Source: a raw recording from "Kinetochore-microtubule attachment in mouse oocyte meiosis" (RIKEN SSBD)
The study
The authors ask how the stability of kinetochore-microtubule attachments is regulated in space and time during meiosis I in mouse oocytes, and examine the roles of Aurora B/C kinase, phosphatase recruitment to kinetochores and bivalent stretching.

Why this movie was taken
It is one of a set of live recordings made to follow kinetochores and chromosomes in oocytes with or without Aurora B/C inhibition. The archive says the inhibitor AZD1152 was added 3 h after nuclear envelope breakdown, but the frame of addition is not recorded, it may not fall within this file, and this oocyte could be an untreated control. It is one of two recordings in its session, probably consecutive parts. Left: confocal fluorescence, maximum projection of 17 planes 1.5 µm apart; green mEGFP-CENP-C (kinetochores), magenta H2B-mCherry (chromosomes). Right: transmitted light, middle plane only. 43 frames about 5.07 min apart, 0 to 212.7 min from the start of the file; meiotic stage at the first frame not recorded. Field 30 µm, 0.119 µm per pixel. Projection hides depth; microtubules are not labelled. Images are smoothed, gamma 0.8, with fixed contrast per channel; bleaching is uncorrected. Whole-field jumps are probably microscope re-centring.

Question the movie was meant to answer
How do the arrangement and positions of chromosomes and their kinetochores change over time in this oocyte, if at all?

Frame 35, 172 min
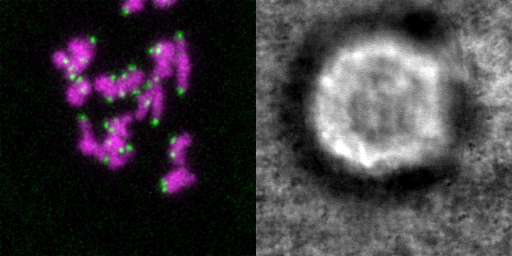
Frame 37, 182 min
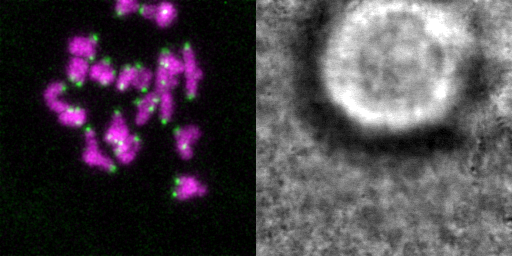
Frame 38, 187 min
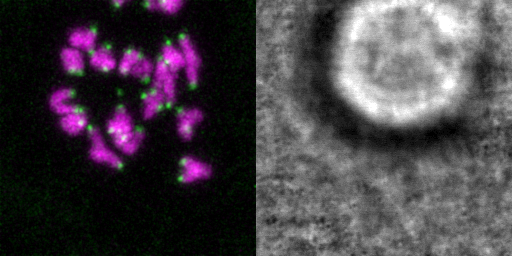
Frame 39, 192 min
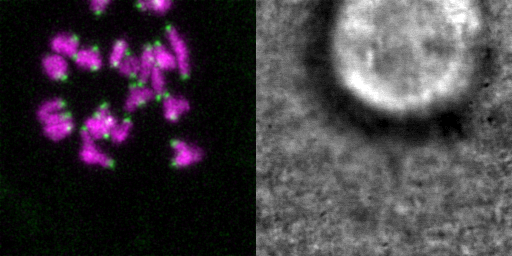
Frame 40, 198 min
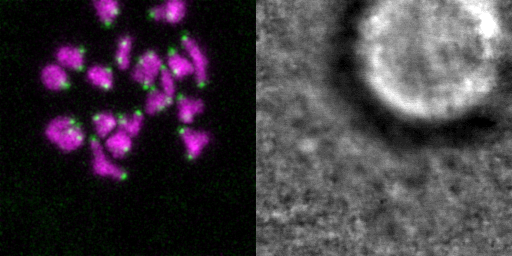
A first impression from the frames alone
Two spatially separate classes of bivalent: elongated and nearly parallel at centre-right, compact with inward kinetochores around the rim. Seen: from about 182 min, and most clearly at 198-213 min, elongated bodies with CENP-C near opposite ends (the slender bivalent and neighbouring rods) gather in the central-right group and lie roughly parallel. Most left and lower bodies are compact or triangular, with both foci close together on the side facing the chromosome-poor space. Inference: opposing attachment may begin in one local domain while rim bivalents are still pulled inward through both homologues, so attachment state would depend on position within the early array. The alternatives are that rim bivalents are tilted in depth, or that the oil droplet overlying the central-right group distorts it.

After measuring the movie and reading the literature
A few egg chromosome pairs look long early
In one mouse egg cell a few chromosome pairs are already long while most are still compact, but the apparent split into two sides depended on how the spots were paired by hand, and earlier stretching of inner pairs is already reported in print.

The tests this claim needs most cannot be run here: three-dimensional kinetochore distances and labelled microtubules. The one extra test that could be run came out against it. When kinetochore spots were paired automatically, the right side had longer pairs than the left in only 1 of 12 frames at p<0.05, and no frame passed the test with direction left free. The strong difference at frame 43, 3.49 against 1.70 µm in 16 pairs, came from unblinded hand pairing. Automatic pairing makes mistakes, so the difference is weakened rather than disproved. A measure that needs no pairing partly favours it: left-hand kinetochores face inward more than right-hand ones in frames 39-43, but not consistently before.

What is plainly seen is narrower. One slender bivalent with kinetochores at both ends is 6.7 µm long at 167 min and holds 6.0-6.7 µm to the end, with a few shorter rods nearby. It lies at the right edge, so this is not centre against rim; a bent pair on the lower rim also has kinetochores 5.7 µm apart. The nucleolus disappears between frames 23 and 24, placing these frames about 55-100 min after envelope breakdown and before the stated drug addition.

The sister oocytes give the normal course in 2 of 2: compact pairs turn their kinetochores inward, then stretch. By eye, central bodies look extended before outer ones in both, but the radial trend is not significant by hand pairing, is significant in only 1 of 21 frames by automatic pairing, and is what projection of a simple shell would give. The side split is absent from both.

Projection could have produced the apparent compact class, since depth is lost, but not easily the long rod, because projection only shortens. The droplet did not optically stretch it: length was equal off and under the droplet. Its mechanical effect is untested, and the rod ran along its edge. At about 50 min the sisters' longest pairs were 2.9-4.0 µm, so this rod is unusual among three oocytes; I withdraw my stronger claim of an hour's lead, as one sister has an extended curved body by about 75 min.

Asynchronous stretching remains the likeliest account, about even odds. Opposing attachment is inference. PMC12457643, which I opened, already reports earlier inner stretching by citing Takenouchi 2024 and shows inner-only stretching when Kif11 is reduced. The source paper was not readable. What is left as new is one early, long bivalent beside a droplet.

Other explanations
(a) Pairing choice and projection create the apparent classes, about 25%. For; a simulated spherical shell of equal 2.5 µm pairs gives rho -0.35 (5-95% -0.67 to 0.02) by projection alone, covering the sisters' hand values of -0.33 to -0.45. Against: the 6.7 µm rod exceeds that model's 99th percentile of 3.9 µm, but the model assumes equal lengths.
(b) Mechanical effect of the roughly 15 µm droplet, about 12%. For: the rod runs along the droplet edge in frames 35-38. Untested.
(c) A large or distal-chiasma bivalent that is simply long, about 10% as the whole account of the rod: fits its constant length. Untested; chromosome identity is unknown.
(d) Optical distortion by the droplet, about 3%. Rod 6.67 µm away from the droplet (frame 34) and 6.71 µm under its footprint (frame 43).

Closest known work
PMC12457643 (opened, passages), Kif11-haploinsufficient mouse oocytes, EMBO Rep 2025: states, citing Takenouchi et al. 2024, that chromosomes moving to the inner region of the spindle equator stretch earlier than those in the outer region; with reduced Kif11 inner bivalents stretch and outer ones do not; control metaphase shows no spatial bias. Same: position-dependent stretching in mouse oocyte MI. Differs: 3D equator coordinates and later stage, against a 2D one-sided impression in one oocyte here. Takenouchi 2024 was searched for and not found; known only through that citation. PMC7363986 (opened, passages): places 3 h after GVBD in mid stretching phase; no spatial analysis in the passages read. PMC7253481 (opened, terms searched, no match). PMC6063951 (not opened, summary only): bivalent rotation. Left as new: at most one early, long, one-sided rod in one oocyte.

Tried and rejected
Side split under automatic pairing: failed, 1 of 12 frames. Centre against rim in the main movie: no relation, or opposite sign in frames 42-43. Side split in sisters: absent. Radial trend in sisters as proof: reproduced by the shell simulation and not supported by automatic pairing. My first statement that long bivalents appear about an hour earlier than in sisters: withdrawn, because L12 has an extended curved body centrally from about frame 23, roughly 75 min after NEBD, and automatic long pairs after that are partly wrong. Optical distortion: not supported. Automatic droplet circles missed in frames 40-41 and were unused; circles elsewhere are approximate. No repeated or black frames in the main file; L12's 15 black frames avoided; display saturation present in both channels. Cannot be run: 3D distances (no stacks), microtubule labelling, droplet-free repeats.

